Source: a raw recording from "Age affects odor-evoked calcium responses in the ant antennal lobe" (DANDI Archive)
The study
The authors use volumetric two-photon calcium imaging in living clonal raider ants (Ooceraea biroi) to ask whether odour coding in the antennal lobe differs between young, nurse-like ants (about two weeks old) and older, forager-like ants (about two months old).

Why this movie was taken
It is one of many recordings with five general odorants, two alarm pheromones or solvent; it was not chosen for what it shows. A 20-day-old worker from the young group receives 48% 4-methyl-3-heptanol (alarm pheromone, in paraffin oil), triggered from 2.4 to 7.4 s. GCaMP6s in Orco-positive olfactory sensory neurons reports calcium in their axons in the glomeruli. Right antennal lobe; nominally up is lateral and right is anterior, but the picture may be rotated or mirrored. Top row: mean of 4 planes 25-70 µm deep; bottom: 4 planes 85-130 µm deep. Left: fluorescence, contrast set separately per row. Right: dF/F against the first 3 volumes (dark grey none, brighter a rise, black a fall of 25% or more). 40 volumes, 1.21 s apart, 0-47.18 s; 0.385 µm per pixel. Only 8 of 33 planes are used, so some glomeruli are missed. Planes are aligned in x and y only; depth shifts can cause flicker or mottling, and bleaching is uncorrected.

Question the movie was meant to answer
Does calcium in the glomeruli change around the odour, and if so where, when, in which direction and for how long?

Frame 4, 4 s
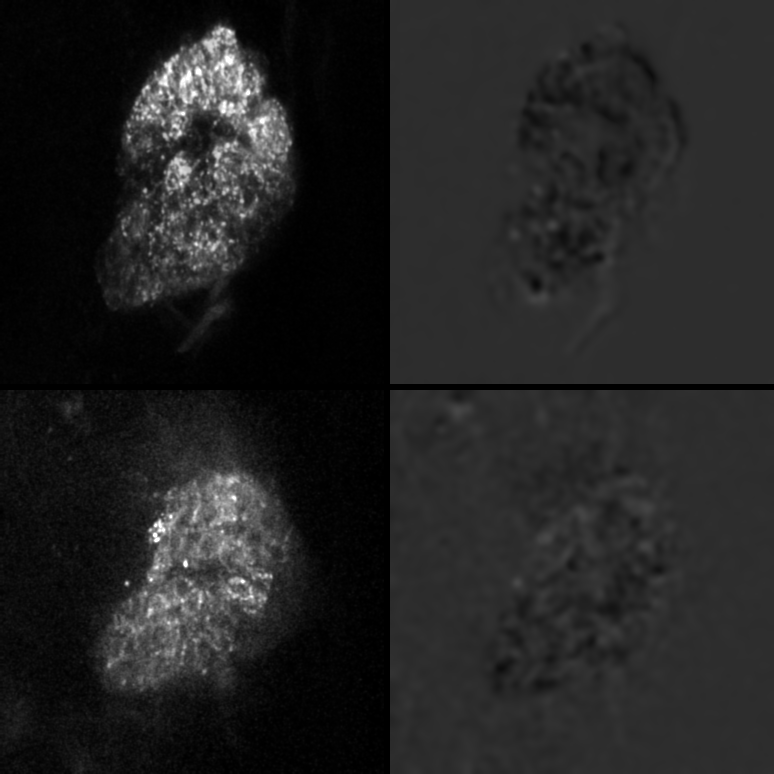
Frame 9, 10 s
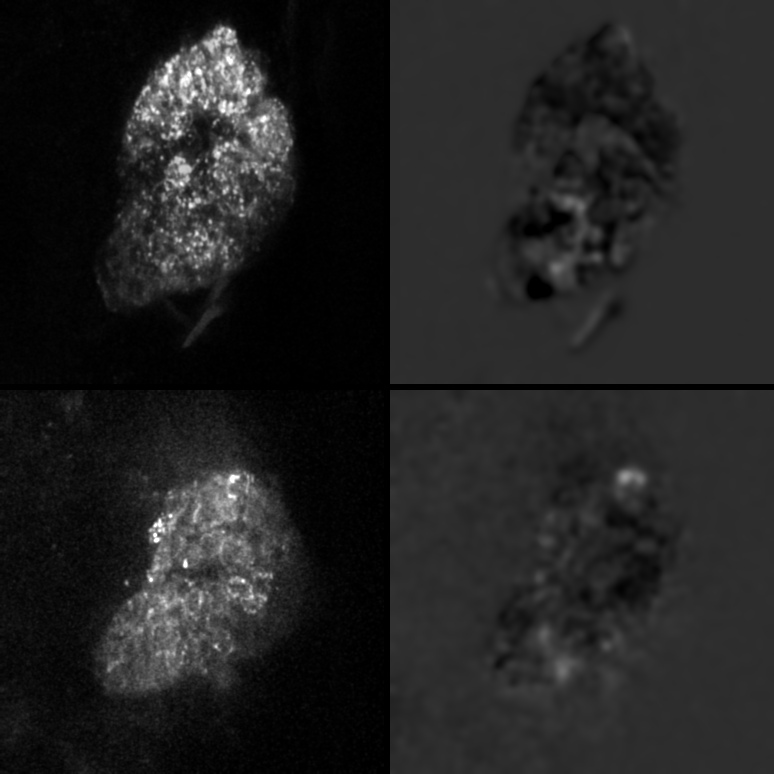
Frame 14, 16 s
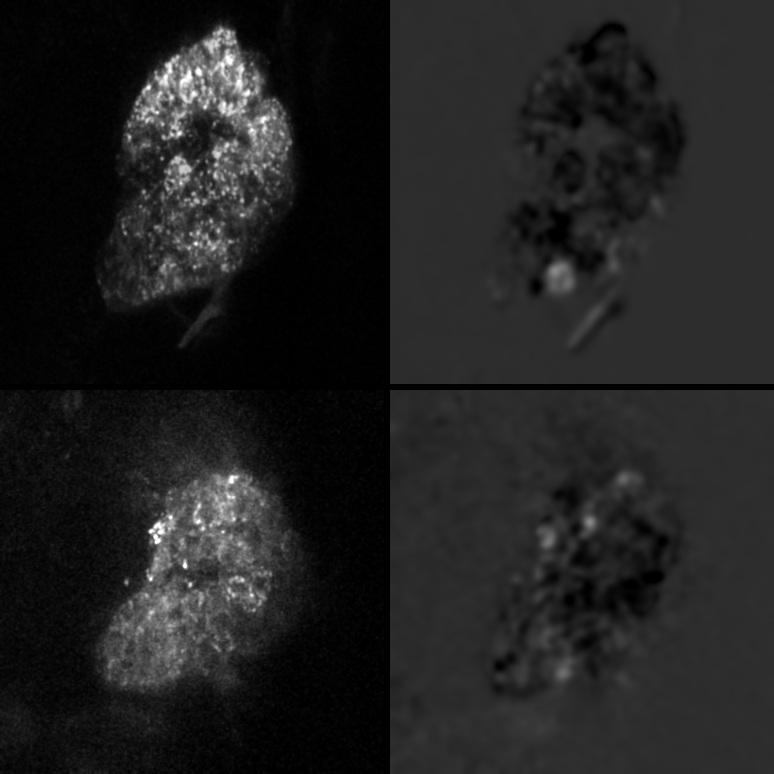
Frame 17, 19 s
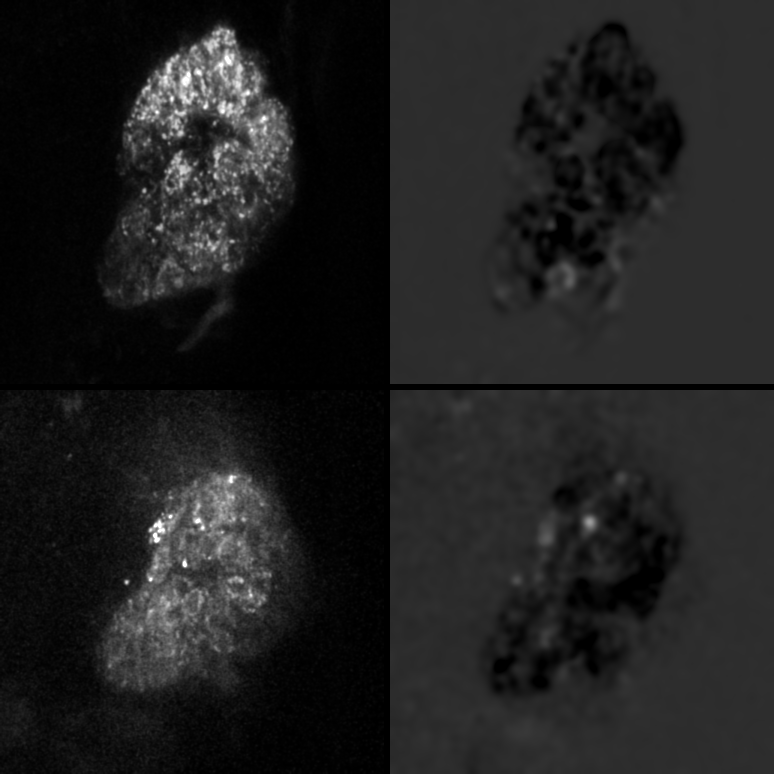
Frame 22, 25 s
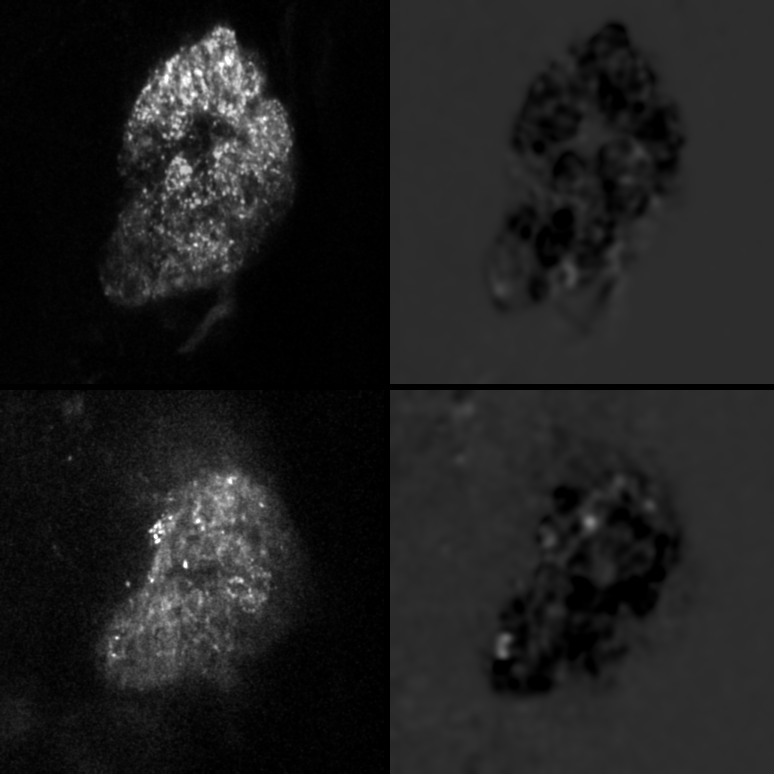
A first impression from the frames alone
A second, medial site rises only after the odour has ended, and does so in both recordings of this pheromone. Seen: a compact shallower patch appears at 10 s, is rounded by 13 s, stays bright to 18 s and thins to a ring at 19-21 s; a deeper patch lies at nearly the same place. Onset is about 2 s after valve closure and 4-5 s after the lateral onset. As noted earlier, this ant's repeat shows it at the same site and time, and ethylpyrazine does not. Inference: these axons may respond slowly or to offset, giving the alarm code a temporal sequence. A stereotyped tissue shift triggered by the odour is the main alternative, since sharply paired bright and dark patches surround it at 10 s.

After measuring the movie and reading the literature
A real medial odour response with common timing
In one young ant, a small spot at the inner end of the smell centre brightens in both recordings of an alarm pheromone, but it does so when several other odour-response sites in this dataset do, so it is more likely a normal response to odour arriving late than a special after-odour signal.

Olfactory sensory axons at the medial end of one 20-day-old clonal raider ant's antennal lobe probably respond to 4-methyl-3-heptanol, as the first reader saw. In 2 of 2 recordings, recomputed and lobe-normalised fluorescence rises there over frames 9-14: 72% shallow and 42% deep in the main movie, 53% and 64% in the repeat, with at most 1 of 300 random sites as high. In an unselected search, the medial sites are the only ones in either recording reaching half-peak at frames 8-10. With ethylpyrazine, in 1 of 1 same-ant recording, they do not rise.

The tests that would settle cause are missing: no solvent trial, reference fluorophore, varied pulse or odour measurement at the antenna. Movement is a serious worry, because 31 of 61 sites above 40% across six movies appear after frame 14, many probably from depth drift, and dark patches adjoin the medial site at frame 9. But the medial rise survives local registration and does not follow image decorrelation. Averaging four planes can distort its shape and merge glomeruli; it would not easily produce the same rise at the same time twice.

The meaning given to the timing is not supported. Onset at 8.5-9.7 s is late only against the nominal 2.4-7.4 s trigger. Eight of 8 comparison sites, for another odour or in other ants, reach half-peak at frames 8-10, though I chose them from a late-window map. The unselected search is less uniform: of the 16 non-medial sites rising by frame 10, 10 do so at frames 8-10 and 6 by frame 7. The medial timing is common, not universal. The authors use frames 1-5 as baseline, 'before calcium responses were typically detected', score frames 9-14, and describe a 3 s delay before air is redirected. I infer delivery delay plus slow indicator and sampling.

The lateral-to-medial sequence appears in 1 of 2 trials: the early lateral rise is 32% in the main movie and 4% in the repeat, while medial timing is unchanged. A dip before the rise is likewise in 1 of 2. The early sites speak against a purely common delay, so slow or offset firing is not excluded.

Fly receptor-neuron axons already show on, off and prolonged responses, and the source paper reports sparse responses to this pheromone and, by caption, plots focal glomeruli over time; I could not view whether this site is among them. I conclude: a repeatable, probably odour-driven response in one ant, with common timing and low interest.

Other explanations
1. Slow, glomerulus-specific onset giving a lateral-to-medial order (about 10%). For: 4 frames between half-peaks in the main trial; 6 of 61 sites in the dataset rise by frame 7. Against: no lateral response in the repeat (0 of 1), while medial timing there is unchanged; 10 non-medial sites share the medial timing.
2. True offset response (about 8%). For: onset 1-2 s after nominal closure; dip before the rise in the main trial. Against: shared timing with sites for another odour; dip absent in 1 of 1 repeat. Pulse-length test not possible.
3. Tissue movement or depth shift as the main cause (about 10%). For: paired bright and dark patches at frame 9, where local correlation falls to 0.93; 31 of 61 sites above 40% appear after frame 14 and many are probably drift; no reference fluorophore. Against: same place and frames in 2 of 2 trials; the only sites at frames 8-10 in both trials are medial; survives xy registration; does not follow decorrelation; present in both depth bands; absent with ethylpyrazine.
4. Bleaching or display scaling: excluded, since bleaching lowers signal and the rise is in recomputed, lobe-normalised fluorescence.

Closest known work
PMC11265976 (source, opened): nearest. Same ants, odour and indicator; sparse alarm-pheromone responses scored at frames 9-14. Differs: this site and its latency are not discussed individually in what I read. What is left as new: at most the latency of one site in one ant, which is not established as special.
PMC5960692 (opened, passages): Drosophila receptor-neuron axons show on, off and prolonged calcium responses (medians 25, 44 and 27%), with some negative responses followed by off responses; so even a true offset response would be a known kind. Differs: fly, other odours and indicators.
PMC13733831 (opened, abstract-length text, no match for odour timing): spontaneous activity in the developing ant olfactory system.
PMC2841603 (search result only): odour calcium imaging in the ant Camponotus fellah.
PMC6397951 (search result only): glomerulus-specific onset latencies in mouse juxtaglomerular cells.
PMC10334690: id recalled from memory for the authors' earlier paper (source's reference 18); not in the open collection, not checked.

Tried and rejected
My first wording, that nearly every responding site shares this timing, was dropped: the comparison sites had been chosen from a late window, and the unselected search gives a wider spread. Whole-lobe late-map correlation between repeats is weak (0.13 shallow, 0.17 deep) and does not support repeatability; mottling probably dominates it, and the site-level test is used instead. The repeat's shallow site lay outside the brightness mask in a check and was missed there; disks and the wider mask in a check find it. A joint-repeat peak search in a check was truncated in the output and is not used. Inhibition then rebound was dropped because the dip is absent in the repeat. Averaging: each panel is a mean of 4 planes, which cannot by itself create a rise timed alike in two trials, but it can merge neighbouring glomeruli, turn depth shift into bright-dark pairs or rings, and prevents true depth registration. The excerpt is complete in time (40 of 40 volumes) but has 8 of 33 planes, so the true centre of the site may be missed.

